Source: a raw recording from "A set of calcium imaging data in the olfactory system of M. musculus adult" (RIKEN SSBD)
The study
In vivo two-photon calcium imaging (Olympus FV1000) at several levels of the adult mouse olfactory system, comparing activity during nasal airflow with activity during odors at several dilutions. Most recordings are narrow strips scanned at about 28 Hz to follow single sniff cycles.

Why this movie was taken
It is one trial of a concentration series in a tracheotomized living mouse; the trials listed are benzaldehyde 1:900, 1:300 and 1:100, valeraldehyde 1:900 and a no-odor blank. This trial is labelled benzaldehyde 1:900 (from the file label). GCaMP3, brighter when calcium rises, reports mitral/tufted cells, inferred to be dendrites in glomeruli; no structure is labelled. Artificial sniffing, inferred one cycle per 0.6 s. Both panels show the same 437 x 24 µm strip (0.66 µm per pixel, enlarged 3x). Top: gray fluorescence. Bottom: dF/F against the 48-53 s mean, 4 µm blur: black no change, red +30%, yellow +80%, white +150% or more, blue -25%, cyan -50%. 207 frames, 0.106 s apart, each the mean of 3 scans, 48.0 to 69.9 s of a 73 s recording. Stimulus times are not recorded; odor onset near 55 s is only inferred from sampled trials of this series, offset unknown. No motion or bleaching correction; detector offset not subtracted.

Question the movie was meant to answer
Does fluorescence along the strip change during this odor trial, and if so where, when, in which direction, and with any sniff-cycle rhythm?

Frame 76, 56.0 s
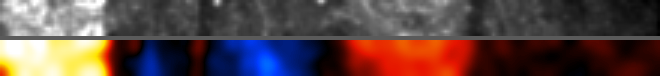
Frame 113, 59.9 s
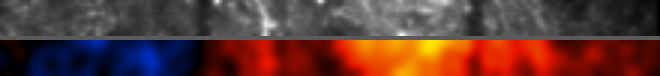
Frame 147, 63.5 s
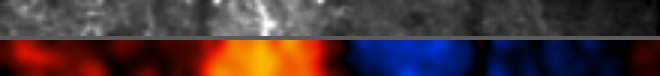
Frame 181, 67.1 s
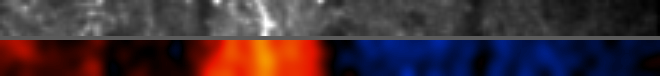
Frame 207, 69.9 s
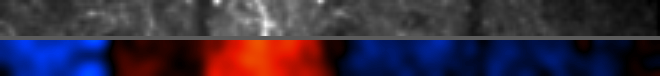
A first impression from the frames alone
Tufts suppressed during odor become persistently active for over 8 s after the presumed odor offset. Seen: dF/F is negative from about 55.2 s, turns positive near 59 s, steps to about 55% at 61.2-61.8 s, and is still 30-45% up at the end with sniff ripple throughout. Established: GCaMP3 decay is far shorter than this. Inference: continuing input or firing holds the calcium up. Earlier notes report the same at other benzaldehyde doses but not after valeraldehyde, although both odors suppress these tufts, so generic rebound is not enough. An odor-specific offset response, a delayed receptor response to lingering odor, or network persistence remain.

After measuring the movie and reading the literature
One glomerulus stays active after benzaldehyde ends
In one mouse, one patch of the smell-processing brain area dimmed when benzaldehyde arrived, began to recover during the odor, then jumped to a high calcium level at the inferred end of the odor and stayed high for the remaining 8 seconds of the clip in 3 of 3 benzaldehyde trials (one per strength), but not in the single trials with valeraldehyde or no odor.

What cannot be tested comes first. There is no valve trace, no variation of odor duration, no repeat at any dose, and no signal from sensory axons. The end of the odor is inferred, and cause and site stay open.

What is seen is clear. In the benzaldehyde 1:900 movie one glomerulus-like territory dims by 19%, climbs above baseline from about 59 s, jumps near 61.3 s to +74%, and is still near +55% when the clip ends. All 13 sniff cycles after 61.8 s exceed the baseline maximum. All 9 sub-blocks rise. Lateral movement, light and averaging cannot produce it, and an assumed detector offset only enlarges it; focus was not measured independently. The reader underestimated the final level. The sniff ripple is present but no larger than before the odor.

The other trials agree: 3 of 3 benzaldehyde trials show it, 1 of 1 blank and 1 of 1 valeraldehyde do not. Valeraldehyde suppresses the territory more, yet it only recovers. That argues against rebound in proportion to suppression, on one trial. It also narrows the finding: recovery from valeraldehyde is itself a 24% jump, so about 40-60% of the benzaldehyde jump may be ordinary release from suppression. What is unusual is the elevated level underneath, which starts building during the odor and lasts.

Could leftover odor hold it up? A neighbouring territory suggests benzaldehyde lingers: its post-offset peak moves from 61.7 to 62.6 to 65.0 s with dose. The finding's jump moves by 0.1 s at most, with early plateaus of 74, 75 and 74%. At 1:100 it is fully on while that neighbour is barely starting. This disfavours a response that simply follows momentary concentration. It does not exclude a saturated or slowly unbinding receptor, and the neighbour may adapt. Release by the adjacent responder is not enough, since it is still strongly active at 1:100. Offset markers in other territories are mostly but not always near 61.2 s. Low ripple does not decide between bulb and nose, because the directly driven first territory is similarly tonic.

The best account is a suppression ending with the odor plus a lasting benzaldehyde-related drive or state. The nearest opened paper, PMC3578271, already shows OFF responses, including in glomerular regions, but transient ones. What remains possibly new is a sustained, dose-insensitive plateau after suppression. Two papers on persistent activity and the source paper could not be read, so I rate it a new case of a known kind. Varying odor duration with a recorded valve, with repeats and glutamate imaging, would decide.

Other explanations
(a) Lingering benzaldehyde. Residual odor very likely exists: G5's post-offset peak moves 61.71, 62.59, 65.00 s as dose rises, G5 half-fall 62.35, 63.95, 67.51 s, and G4 decays over about 5 s at 1:100. The purely instantaneous version is disfavoured (about 15%): G3 timing moves by 0.1 s at most, and at 1:100 G3 is +77% at 61.8 s while G5 is +8%; at 1:900 during delivery G3 is only -21 to +39%. Caveats: G5 may adapt or be inhibited, so it is an imperfect concentration gauge. A saturated or slowly unbinding receptor driven by residual odor is NOT excluded and belongs to component (2).

(b) Release from G4 inhibition alone (about 5%): at 1:100 G3 jumps while G4 is still +82 to +63%; in valeraldehyde G4 falls and G3 only recovers. G4 did begin to fall at that moment, and unseen glomeruli could inhibit G3.

(c) Rebound scaled to suppression (about 5%): 1 of 1 valeraldehyde trials goes against it. Odor-specific inhibition of another kind is open.

(d) Valve or airflow change alone (about 5%): the blank shows G1 +22%, G2 -15% and small G4 steps at inferred times, but no G3 plateau.

(e) Focus, motion, gain, slow indicator (about 5%).

(f) Self-sustained bulb activity: a subset of (2). Added ripple on the plateau is 3-6% for a 54-73% mean, versus 19-27% in G4 during benzaldehyde; but G1's early odor response (131-152% mean, 10-11% added) is equally tonic, so this does not discriminate.

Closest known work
Nearest opened: PMC3578271 (passages). Juxtaglomerular neurons with transient calcium OFF responses tracking odor offset when duration was varied; OFF in 3% of cells and 2% of 91 responding glomerular regions. Same: offset-locked rise, also at glomerular scale. Different: transient, not labelled M/T dendrites. Left as new, if it holds: suppression in the same territory followed by a plateau of at least 8 s, with the same height and timing over a 9-fold dose range.

PMC8059884 (passages): glutamate onto M/T; some increases return slowly after offset and M/T suppression is mostly mirrored by glutamate. Favours a sensory origin; no suppressed-then-elevated case in the passages read.

PMC6397952 (passages): M/T responses to concentration decrements, on a single-sniff scale.

PMC4254087 (passages): mitral bursts over 100 s and bistability in rats; neighbours asynchronous, unlike a whole-territory rise.

PMC11908152 (passages): non-monotonic M/T glomerular dose responses, benzaldehyde included; fits G5.

PMC3610170 (passages): offset responses from sniff bursts in awake mice; here the ripple frequency is constant.

PMC7335155 (passages): receptor-level antagonism; no offset result in passages read.

Not read: Patterson 2013 afterimage, PMC3761593 (not open); Matsumoto 2009 persistent mitral discharge (citation only). By title these are closest on persistence and may already cover it.

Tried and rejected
Low ripple as proof of non-sensory origin: rejected, G1 is equally tonic. Carry-over from absolute baselines: rejected, baselines, dark gaps and puncta all differ between movies, so display scaling or recording conditions may differ. Treating the whole jump as a special OFF response: narrowed after the valeraldehyde return was found to account for +24%. Full literature test of persistence: two papers closest by title unreadable, searches exhausted.

